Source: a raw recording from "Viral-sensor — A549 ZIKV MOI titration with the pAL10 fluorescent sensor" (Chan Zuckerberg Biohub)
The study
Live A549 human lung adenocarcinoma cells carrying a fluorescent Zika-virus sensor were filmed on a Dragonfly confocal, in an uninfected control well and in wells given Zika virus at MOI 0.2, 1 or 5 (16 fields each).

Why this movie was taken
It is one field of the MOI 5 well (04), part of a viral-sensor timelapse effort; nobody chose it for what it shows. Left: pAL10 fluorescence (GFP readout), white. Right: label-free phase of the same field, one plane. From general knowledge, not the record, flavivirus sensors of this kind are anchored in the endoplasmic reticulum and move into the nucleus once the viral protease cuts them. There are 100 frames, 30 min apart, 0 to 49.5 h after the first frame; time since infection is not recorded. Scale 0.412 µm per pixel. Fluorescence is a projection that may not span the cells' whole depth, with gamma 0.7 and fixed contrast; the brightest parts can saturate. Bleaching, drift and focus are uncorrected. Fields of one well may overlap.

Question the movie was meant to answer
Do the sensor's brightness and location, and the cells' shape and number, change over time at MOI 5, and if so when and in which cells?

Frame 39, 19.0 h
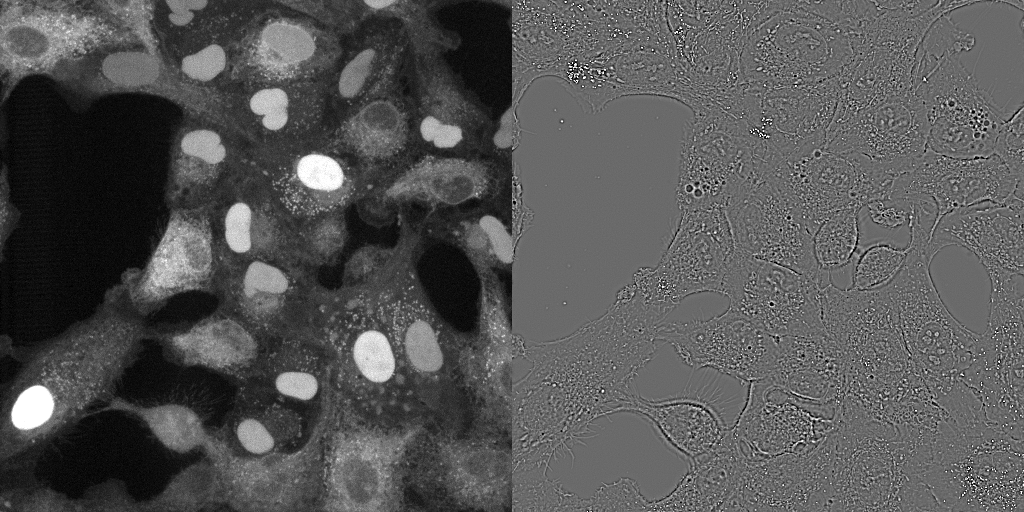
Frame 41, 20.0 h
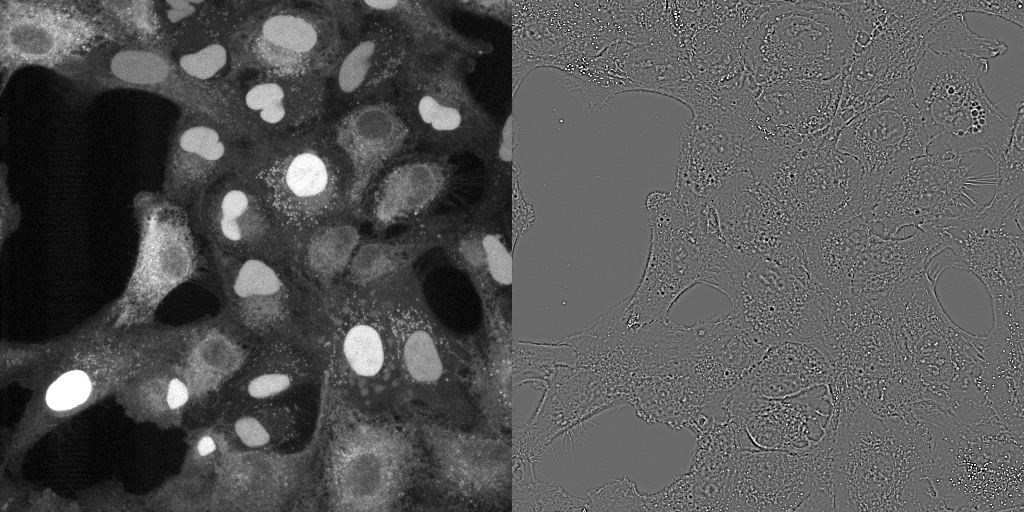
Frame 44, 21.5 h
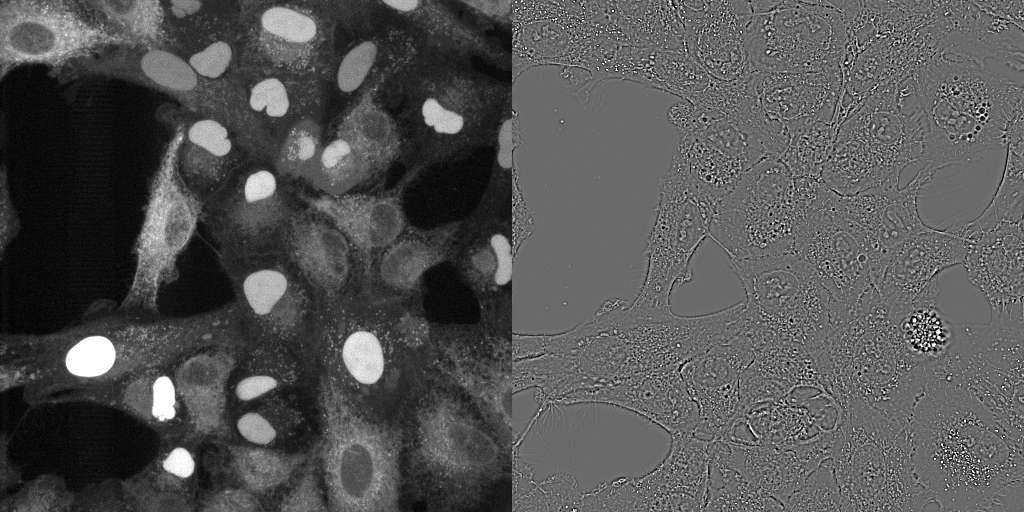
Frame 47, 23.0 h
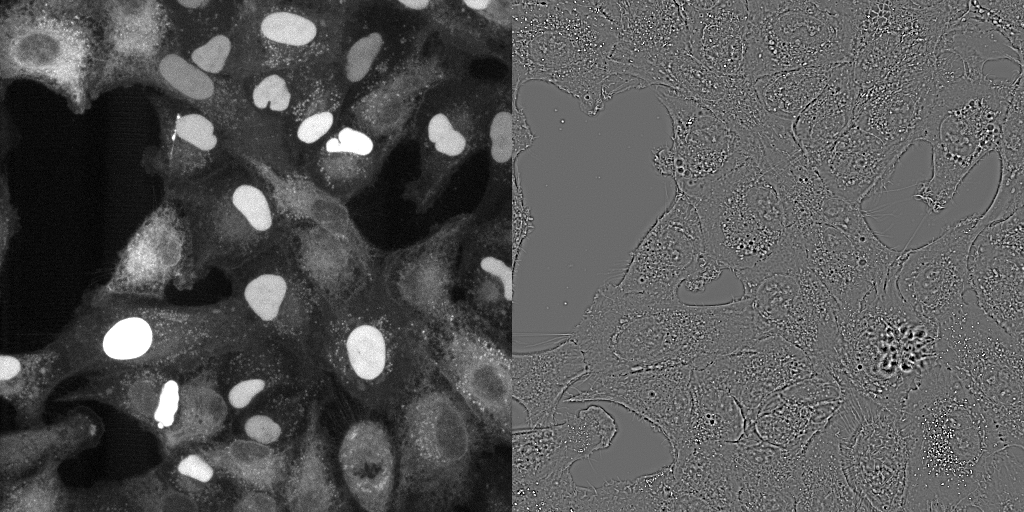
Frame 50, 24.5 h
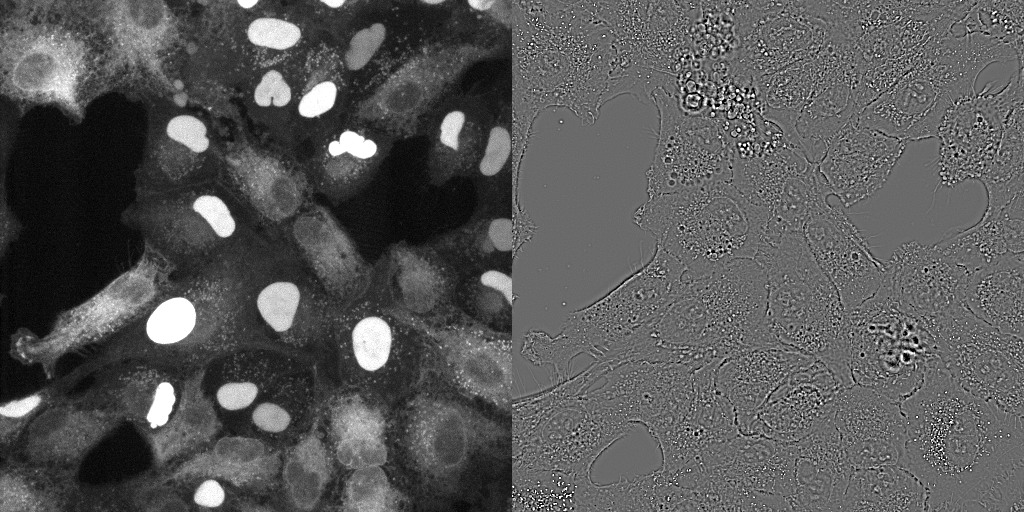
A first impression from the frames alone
Switched cells may open the nuclear envelope before they round up for mitosis. In several switched dividers, freed reporter floods a body that is still spread or angular: the free-edge cell at 18.5 h, the tailed oval-nucleus cell at 29.5 h with a C-shaped nucleus, and the notched cell at 32 h, still only an angular oval at 32.5 h. The bright unswitched divider near 4.5 h was already round once its nuclear outline was gone. From general knowledge, rounding normally begins in prophase, and poor rounding harms spindle assembly. Delayed or incomplete rounding in infected cells would be an unexpected route to the lobed daughter nuclei and satellite bodies. Frames are 30 min apart, so the order could be a sampling effect in some cells.

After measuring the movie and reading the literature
Uninfected cells also divide before rounding up
Some Zika-infected cells lose their nuclear boundary while still flat and angular as they start to divide, but 10 of 12 uninfected cells measured here did so too, so pictures taken every 30 minutes show no special effect of the virus on the order of events.

An animal cell entering mitosis pulls in its edges, rounds up and opens its nuclear envelope. The first reader saw switched, Zika-infected A549 cells whose freed reporter flooded a spread body, and suggested that infection makes the envelope open before rounding.

The decisive tests, fast imaging with chromatin and tubulin markers and areas normalised to each cell's interphase size, could not be run. The test that could be run, shape at opening against uninfected cells, does not support the claim.

What is seen: 3 of the 4 named cells (f38, f60, f65) are open while spread or angular. The fourth was compact when first seen open at f64. At f60 a C-shaped nucleus still outshines the body; one frame later they match.

The contrast fails. The unswitched cell used as the round reference is polygonal at f10, and two neighbours have lost their outlines while elongated. In two uninfected movies, 10 of 12 measured divisions were not round at the first open frame (9 of 12 if one faint call is moved), against 7 of 8 switched divisions in three infected fields. Median solidity and circularity are almost the same. One uninfected cell, field_0_3_001000 f29, closely resembles f60.

Some numbers go the other way. Three of 8 switched cells, and no uninfected cell, exceeded 1231 µm2 (p=0.049). Replacing two partial-spill frames by fully open ones leaves 1 of 8 (p=0.40); dropping two clipped outlines instead gives 3 of 6 (p=0.025). Switched cells also took a median of 2 frames against 1 to become two bodies (p=0.007, or 0.04). These comparisons are post hoc and unblinded. Equality is not shown, and a delay of minutes is not excluded.

Could the imaging create the effect? The 30-min excerpting can: HeLa rounding lasts about 14 min and begins about 6 min before the envelope opens (PMC3763371), so cells caught at opening should be part-rounded. Gamma and saturation make early spill conspicuous and hide nuclear loss at f59. The projection may miss the cell's upper part, so area is a footprint and height is unknown; this applies to both groups. Drift and repeated frames do not explain it.

The suggested consequence gains no support: the cell that stayed angular longest made smooth round daughter nuclei, and the split nucleus was cleft before opening. Mechanism is untested throughout. Zika-damaged mitosis is already published in neural progenitors (PMC5180086). What remains is ordinary mitosis in this reporter line, with nothing demonstrably new.

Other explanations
1. Infection delays rounding relative to opening, about 8%. For: 3 of 8 against 0 of 12 very large cells; f60-62. Against: solidity and circularity alike; excess falls to 1 of 8 when fully open frames are used; the f64 cell was compact.
2. Envelope leak before true breakdown, about 5% as the main cause. For: 2 of 8 switched cells (main f60, field_0_4_003000 f60) brighten in the body while the nucleus is still outlined. Against: both divide within 1-1.5 h, and a graded opening is expected at mitotic entry. MOI 1 f81 spilled without a seen division and was excluded.
3. Detection asymmetry: a contributor, not exclusive of ordinary mitosis; would by itself produce larger apparent areas at 'opening' in switched cells.
4. Switched cells are simply larger or flatter: not tested, since interphase areas were not measured.

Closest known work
PMC3763371 (opened), nearest: HeLa rounding timed every 2 min against envelope breakdown; starts about 6 min before, lasts 13.6 min; Ect2 loss slows it to 31 min; large or multinucleate cells are noted to delay it. Same: shape change spans opening. Differs: HeLa, no virus. Left as new: nothing beyond seeing it in this A549 reporter line.
PMC5778756 (opened): HeLa cells kept flat by active Rap1 lose the nuclear barrier while flat. Differs: forced, no virus.
PMC5180086 (opened): Zika-infected neural progenitors show laggards, micronuclei, multipolar spindles, extra centrosomes. Differs: not A549; no rounding-versus-envelope timing in the passages read.
PMC9640912 and PMC9106588: search openings only.

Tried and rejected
The reader's round unswitched reference: angular by eye. Shape difference: none in solidity or circularity under five ways of choosing cells; large-area excess depends on partial-spill frames but strengthens when clipped cells are dropped. Drift and repeats: do not explain the shapes. Lobed daughters from poor rounding: not testable without chromatin; f60's daughters at f64 were smooth and round, and the split nucleus was cleft from f60-63, before opening. Uninfected f56, f65, f79 (spread) and f86 (oval) seen but not measured; field_0_3_003003 f50 is ambiguous and left out.

